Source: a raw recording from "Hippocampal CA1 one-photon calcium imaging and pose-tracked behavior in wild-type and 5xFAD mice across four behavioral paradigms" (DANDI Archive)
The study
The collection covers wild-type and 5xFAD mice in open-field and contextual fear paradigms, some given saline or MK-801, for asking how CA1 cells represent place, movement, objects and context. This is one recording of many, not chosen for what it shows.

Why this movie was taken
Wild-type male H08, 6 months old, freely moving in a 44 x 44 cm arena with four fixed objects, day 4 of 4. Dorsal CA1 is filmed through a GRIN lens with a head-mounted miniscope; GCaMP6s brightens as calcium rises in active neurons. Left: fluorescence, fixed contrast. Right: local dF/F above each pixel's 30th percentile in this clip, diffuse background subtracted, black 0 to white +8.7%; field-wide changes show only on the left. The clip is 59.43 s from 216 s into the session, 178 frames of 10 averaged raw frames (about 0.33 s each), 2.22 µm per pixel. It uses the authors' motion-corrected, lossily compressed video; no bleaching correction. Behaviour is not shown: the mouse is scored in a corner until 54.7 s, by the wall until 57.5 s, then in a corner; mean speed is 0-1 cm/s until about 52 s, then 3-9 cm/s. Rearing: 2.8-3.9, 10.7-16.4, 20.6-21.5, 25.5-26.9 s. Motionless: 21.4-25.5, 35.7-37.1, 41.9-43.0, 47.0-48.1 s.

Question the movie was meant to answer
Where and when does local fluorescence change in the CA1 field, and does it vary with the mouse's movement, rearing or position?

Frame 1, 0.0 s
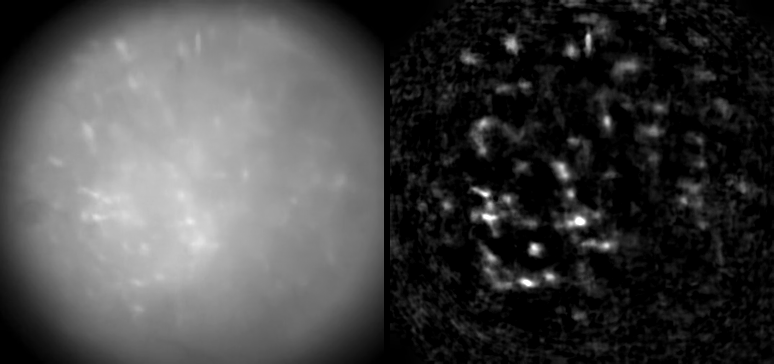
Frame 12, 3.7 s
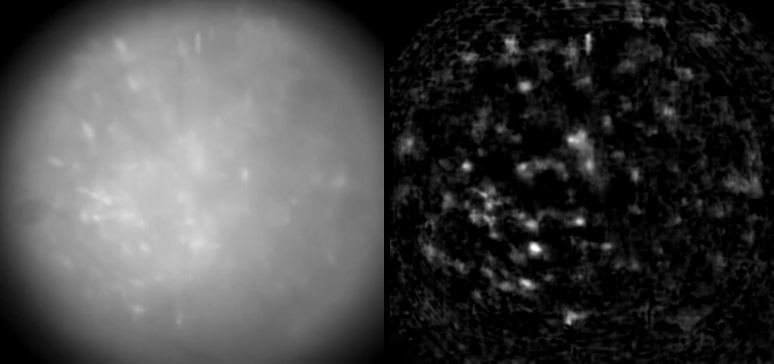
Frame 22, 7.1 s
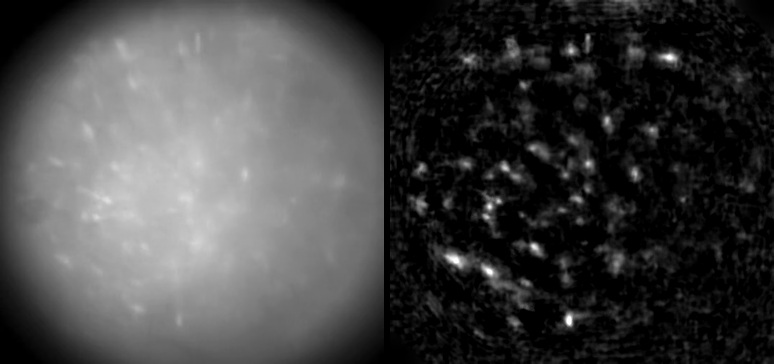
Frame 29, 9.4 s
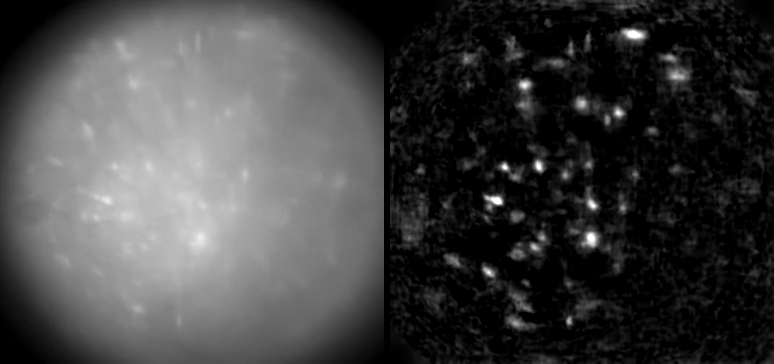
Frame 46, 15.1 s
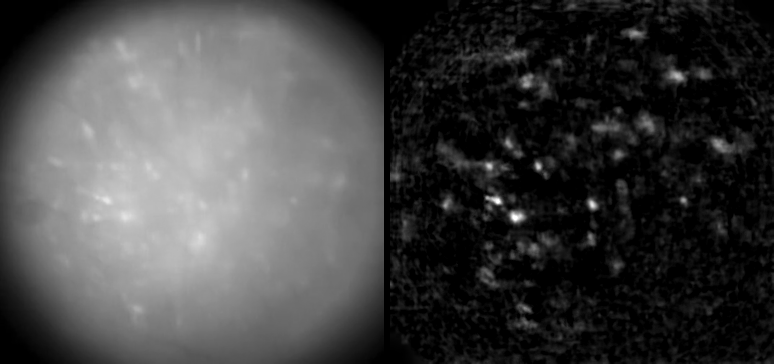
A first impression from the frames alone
The direction in which off-axis sites are stretched differs between rest and late movement, and may serve as a built-in focus gauge. Seen: during rest, several active peripheral sites are stretched along the rim (the upper-edge pair at about 17 to 28 s, the outer band at 5 to 7 s). At 57 to 59.4 s several upper-edge sites that brighten together are stretched toward the field centre, beside dark margins; a few such sites were also present at 0 s. Known optics: off-axis astigmatism, common in GRIN lenses, stretches a point source radially on one side of focus and tangentially on the other. Inference: the late joint brightening may be a depth shift bringing radially blurred structures forward, while the tangential rest sites lie at another depth. The notes left focus change open; blur orientation could separate it from neural co-activation.

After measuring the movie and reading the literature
Edge-spot stretch mostly fixed, not a focus gauge
Spots near the edge of this brain-imaging field are mostly stretched along the rim at rest and more often toward the centre when the mouse later walks, but the spots that can be checked mostly kept their own shapes, so a different set of spots lighting up explains this better than a change of focus, which a small leftover trend does not fully rule out.

What could not be tested comes first: no focus sweep of this lens exists here, so the optical meaning of blur direction is unproven, and the direct test of my own explanation is only borderline (p about 0.06).

Seen: active spots near the lens edge are mostly stretched along the rim during rest, and those that brighten as the mouse walks at the end are more often stretched toward the centre. The index moves from about -0.4 to +0.2 beyond 130 px (11 late detections); by site, 9 of 13 late spots are on the centre-wise side. It is not cleanly rest against movement, because the first four seconds, at rest, also score +0.17.

A focus change should alter individual spots. Of 95 candidate peaks, 46 could be followed in plain fluorescence. The mean change from rest to late was +0.041 +/- 0.026, 39 of 46 changed little, and 30 of 31 clearly oriented ones kept their direction; 29 of 31 also matched the day before. Late-bright spots had the same sign the previous day in 9 of 11 cases, and their earlier shape predicts their late shape (r 0.85). Brightening does not depend on orientation. This favours a change in which spots are bright over mostly fixed footprints, roughly 0.8 likely.

Several results go the other way. All seven large changes went centre-wise, tangential spots became less so by 0.15 against 0.02 in a rest control, and H08 shows a weak within-site trend in rise maps on both days. Active tangential transients mixed into the rest average could cause this, but I have not tested that. Blur changes of 1 to 1.5 px are within error. I therefore leave 0.12 for a small focus contribution.

No sign flip with movement occurred in four other movies with movement, though all four leaned slightly the same way. Part of the rim-wise average may be generic, as dark blobs show it too, but they may be side lobes of bright ones.

Processing matters. The rise map depends on a clip baseline and background subtraction, and a field-wide rise of 28% makes some standing spots appear. Each frame averages ten raw frames of compressed video, and one minute with one walking bout was sampled; smear inside a frame cannot be checked, though sideways smear would point one way across the field rather than radially (inference). Cross-day permanence is shown for one mouse.

Astigmatism with separate focal planes in GRIN lenses is established (PMC10838304). The record read does not mention this and no source paper was found. Nothing new is established; the result is a caution.

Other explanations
1. Depth shift with astigmatism (first reader). For: 7 of 7 large changes go radial, tangential sites +0.151 late, positive within-site trend in H08. Against: mean change not significant (46 sites), 30 of 31 signs kept, radial sites do not change (-0.007), amplitude change unrelated to orientation, no sign flip in 4 movies; on day 3 the block containing the fastest bout (f85-96) scored -0.36; f1-12 at rest scored +0.17. About 0.12 for a real contribution. The needed test, a focus sweep of this lens, cannot be run.
2. Field-wide gain leaking into the right panel. For: x120 y45, x198 y40 and x132 y82 rise about as the 28% field rise predicts (31.1 vs 28.6, 11.0 vs 10.6, 17.1 vs 16.9). Against: x184 y50, x78 y58, x97 y99 reach about twice prediction; right-panel match to static structure does not follow brightness (r -0.22). Partial.
3. Registration residual. Late y shift -0.05 to -0.4 px; minor.
4. Movement-linked activity. Some radial and tangential sites exceed gain. On day 3 pooled radial sites do not rise with speed (rho -0.40, p 0.03). Undecided from one bout.
5. Generic rim bias from shading, filtering or compression: dark blobs are also tangential at rest (-0.15 +/- 0.03, n 93; bright -0.20 +/- 0.02, n 235). Dark blobs may be side lobes of bright ones, so this is not independent; late there are only 3, too few to test a flip.
6. Sharper vessels from refocus: vessel contrast is 0.84 of gain prediction (27 points), not sharper; a contrast loss could also be haze or defocus.

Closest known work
Nearest opened: PMC10838304 (passages): GRIN lenses dominated by astigmatism growing off axis, with separate tangential, medial and sagittal focal planes. Same optics; differs in being two-photon lens correction with no movement gauge.
PMC12048154 (passages): uncorrected GRIN endoscopes have strong astigmatism and distorted PSF in the lateral field; two-photon, no time-varying orientation.
PMC3141032 (passages): GRIN objective aberrations corrected by adaptive optics; no behaviour.
PMC7318612 (abstract only): frame-by-frame z-displacement from a reference volume, two-photon; same aim, other method.
PMC10197144 (abstract only): extended depth of field miniscope using a GRIN aberration model.
Left as new: nothing established. Using blur orientation as a focus gauge in a miniscope was not found in these few searches, but is not demonstrated here.

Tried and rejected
Lens centre from brightness contours was unstable; image centre used and others tested with the same result. Gain leak as the sole cause failed. Movement driving the radial group failed on day 3. The rise-map contrast alone favours the first reader; site-by-site shapes mostly do not. My first draft missed the one-sided large changes (7 of 7 radial) and the borderline selection test; both were found on re-check and lower my confidence.

